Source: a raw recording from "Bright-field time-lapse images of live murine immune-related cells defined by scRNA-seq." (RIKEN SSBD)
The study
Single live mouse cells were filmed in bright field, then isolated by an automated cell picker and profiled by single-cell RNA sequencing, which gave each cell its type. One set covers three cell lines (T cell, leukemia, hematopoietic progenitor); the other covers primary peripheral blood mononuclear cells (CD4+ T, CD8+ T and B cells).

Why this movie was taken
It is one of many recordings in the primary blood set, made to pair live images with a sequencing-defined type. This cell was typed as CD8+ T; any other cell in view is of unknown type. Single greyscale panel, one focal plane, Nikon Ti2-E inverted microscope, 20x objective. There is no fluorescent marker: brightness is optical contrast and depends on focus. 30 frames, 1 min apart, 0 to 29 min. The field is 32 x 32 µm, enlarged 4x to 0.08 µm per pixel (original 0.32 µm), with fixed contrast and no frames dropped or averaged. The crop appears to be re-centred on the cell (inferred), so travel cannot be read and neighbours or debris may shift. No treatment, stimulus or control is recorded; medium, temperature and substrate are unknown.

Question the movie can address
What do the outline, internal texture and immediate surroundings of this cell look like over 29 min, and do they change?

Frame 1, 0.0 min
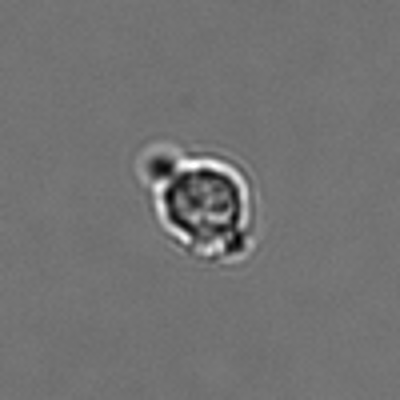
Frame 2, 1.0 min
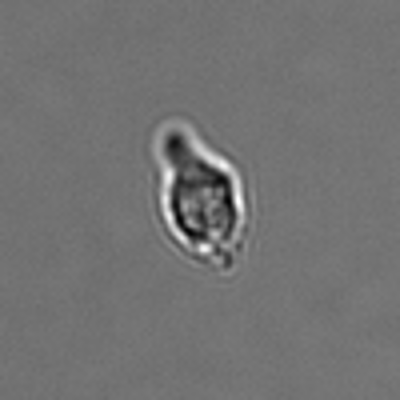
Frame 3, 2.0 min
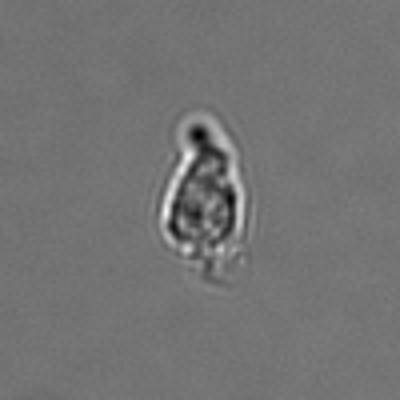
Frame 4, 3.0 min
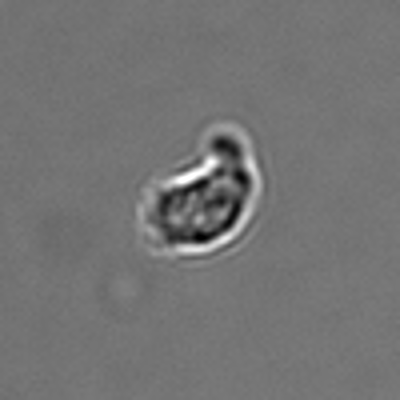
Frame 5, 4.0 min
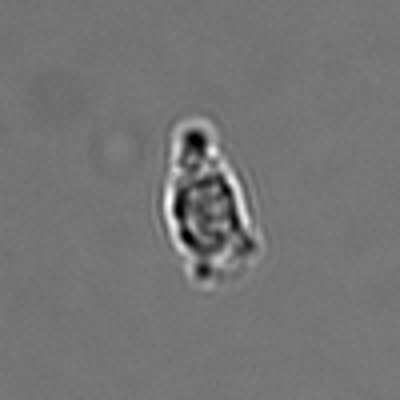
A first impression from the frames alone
The trailing rear conflicts with simple flow-driven drift, so stage or camera-frame motion needs testing. Frames and notes: the cell moves about 12 µm/min while polarised and about 9 µm/min as a sphere, on broadly the same course, with the knob trailing while polarised. Round cells elsewhere move similarly. Established knowledge: in flow, a raised, weakly attached uropod can act like a wind vane and point downstream. If fluid were pushing this cell along its course, a raised knob should be swept to the leading side; it instead trails for 19 min. Inference: either flow near the substrate is weak and much of the shared motion is slow stage or sample movement, or active polarity overrides the flow. The background texture and the marks at 3-5 min may be fixed to the optics, so they show motion in the camera frame rather than over the substrate. The notes did not consider stage motion.

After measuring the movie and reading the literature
Trailing T-cell tail does not reveal stage motion
The rear knob of this T cell does trail its motion, but its body points along the path seen by the camera and an object in a sibling dish stayed still, so a sliding microscope stage is unlikely to explain most of its travel, although the stage was not tested directly in this movie.

A crawling T cell has a ruffling front and a narrow rear knob, the uropod. The first reader saw this knob on the upstream side of a path shared with round cells, argued that flow should have swept it downstream, and suspected stage motion.

Limits first. This movie holds no unambiguous dish landmark, so its stage motion is tested only through cell shape, and flow was measured nowhere.

The observation stands. Registering the background texture restores the travel that re-centred cropping removes. Two plates share that texture (z 49.6), so it is optical there and, by inference, here. The cell moved 11.6 µm/min while polarised and 8.75 once round. The hand-marked axis lay within 45 degrees of the step just made in 19 of 19 steps.

Stage motion as the main cause is unlikely. In plate5_18 a large object outside the optics stayed within 1 px in 19 of 19 frame pairs while the cell passed it, and an injected shift was recovered in 19 of 19. In plate3_62, from the same plate as this movie, a particle held still for the only interval available. In this movie, a moving stage could not rotate the cell, yet the axis fits the raw camera-frame step better than the step minus the round-phase velocity in 16 of 19 steps, 8 against about 40 degrees. Three steps went the other way. The range of allowed stage velocity along the course, -3.5 to 4.0 µm/min, excludes the full 8.7 but not a smaller part. In plate2_14, which winds through wide turns, the raw step wins in 23 of 23.

One result cuts against a simple steering story. The axis matches the past step beyond every circular shift (8.2 degrees, best shift 15.6) but not the next step (15.8, best shift 8.9). A tail lagging behind an active cell would do this, and so would a tail that sticks briefly and is pulled out by flow. Active migration is therefore favoured, not shown.

The supposed conflict is weak. The wind vane concerns cells held at the front; the same literature describes a rear-attached state moving downstream, and trailing uropods also occur in cells swimming without adhesion.

The round phase remains open. A sphere moving almost straight, on a course shared by four of five other movies, is most simply drifting or rolling. One B cell nearly stopped beside a fixed object and later resumed, which fits shelter or adhesion.

No paper was found. Nothing biological is new here; uncropped fields with beads would settle the flow.

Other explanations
1. Stage or sample motion is the main cause. For: shared course in 5 of 6 movies. Against: still object in plate5_18, axis test in 2 of 2 polarised movies, and two plate-3 movies with different speeds (10.0 and 3.9 µm/min net) and uncorrelated steps (r 0.08, -0.15), though simultaneity is unknown. About 5%; a minor part, up to about 4 µm/min, remains possible.
2. Uniform flow adds to active crawling throughout. For: round cells drift the same way; with the axis at the start of the step, the fitted constant drift is (2.0, 4.0) µm/min with y range 1.2-6.0, above zero. Against: with the axis at the end of the step it is (1.0, 2.5), bootstrap x -0.5 to 2.4, y 0.4 to 4.0, below the round (5.6, 6.6); the angular fit gives near zero. Weak drift while polarised is possible. 15%.
3. Flow pushes a cell whose rear sticks briefly, so the tail trails passively. For: the axis matches the past step better than the next (8 vs 16 deg), and only the past-step match beats every circular shift. An active cell's lagging tail gives the same. Against: knob never stationary at 1-min sampling, ruffled front opposite the knob, and plate2_14 trails through wide turns. 20%.
4. Wind-vane conflict as stated. The published wind vane concerns a cell held at the front and slower than the liquid. A freely carried cell feels little steady wind; one outrunning the liquid feels a headwind that would push the knob back. The premise does not discriminate (physical inference, not tested).
5. Texture moves with the sample. Rejected for plate5_18 and plate8_29, which share it; inferred for the rest.

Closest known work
Nearest opened: PMC8058417 (passages read). Polarised human effector T cells with a trailing uropod, in flow assays at 1-10 dyn/cm2 and also swimming near a non-adhesive floor. Same: trailing uropod, with or without adhesion. Differs: human, activated, controlled flow.
PMC10651737 (passages read): review. Detached uropod as a passive wind vane with upstream migration on ICAM-1, and the opposite state, rear attached and front detached, with downstream migration on VCAM-1. Same: uropod polarity relative to flow. Differs: imposed shear, known ligands. A rear knob on the upstream side is thus an accepted state.
PMC6527389 (abstract only): CD4 T cells go upstream on ICAM-1, downstream on VCAM-1.
PMC11520405 (abstract only): immune-cell velocities above 10 µm/min, so this speed is ordinary.
The original wind-vane paper (Valignat 2014) was not found or opened.
Left as new: nothing biological; only the dataset-specific check that the background is optical and that stage motion is not the main cause.

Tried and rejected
A check knob analysis: marking offset, replaced. Automatic landmark registration in plate2_14 locked onto the cell and was discarded; the direct centroid of its dark dot stays within about 0.6 px over frames 10-16, but the dot may be optical and is not counted. Small debris in plate5_18 stayed near (153, 152) px in frames 7, 8, 10, 11; frame 9 was contaminated. Main mosaic against the other five: no match, so the marks at 3-5 min could not be assigned. Circular shifts: the regression on the axis before the step does not beat every shift in either movie (6.8 vs 8.82; 3.72 vs 4.48), nor does its angular match (15.8 vs 8.9; 33.9 vs 21.5). Subtracting a negative half of the round velocity slightly improves that match (14-15 vs 16 deg). Shared course over six movies: resultant 0.90, p about 0.008, but movies may not be independent. Cropping: re-centring removes travel and was undone by registration; it cannot create knob or axis. Centroid shifts from shape change are under 1 px, and results are the same with or without them. One-minute sampling could hide brief anchoring.

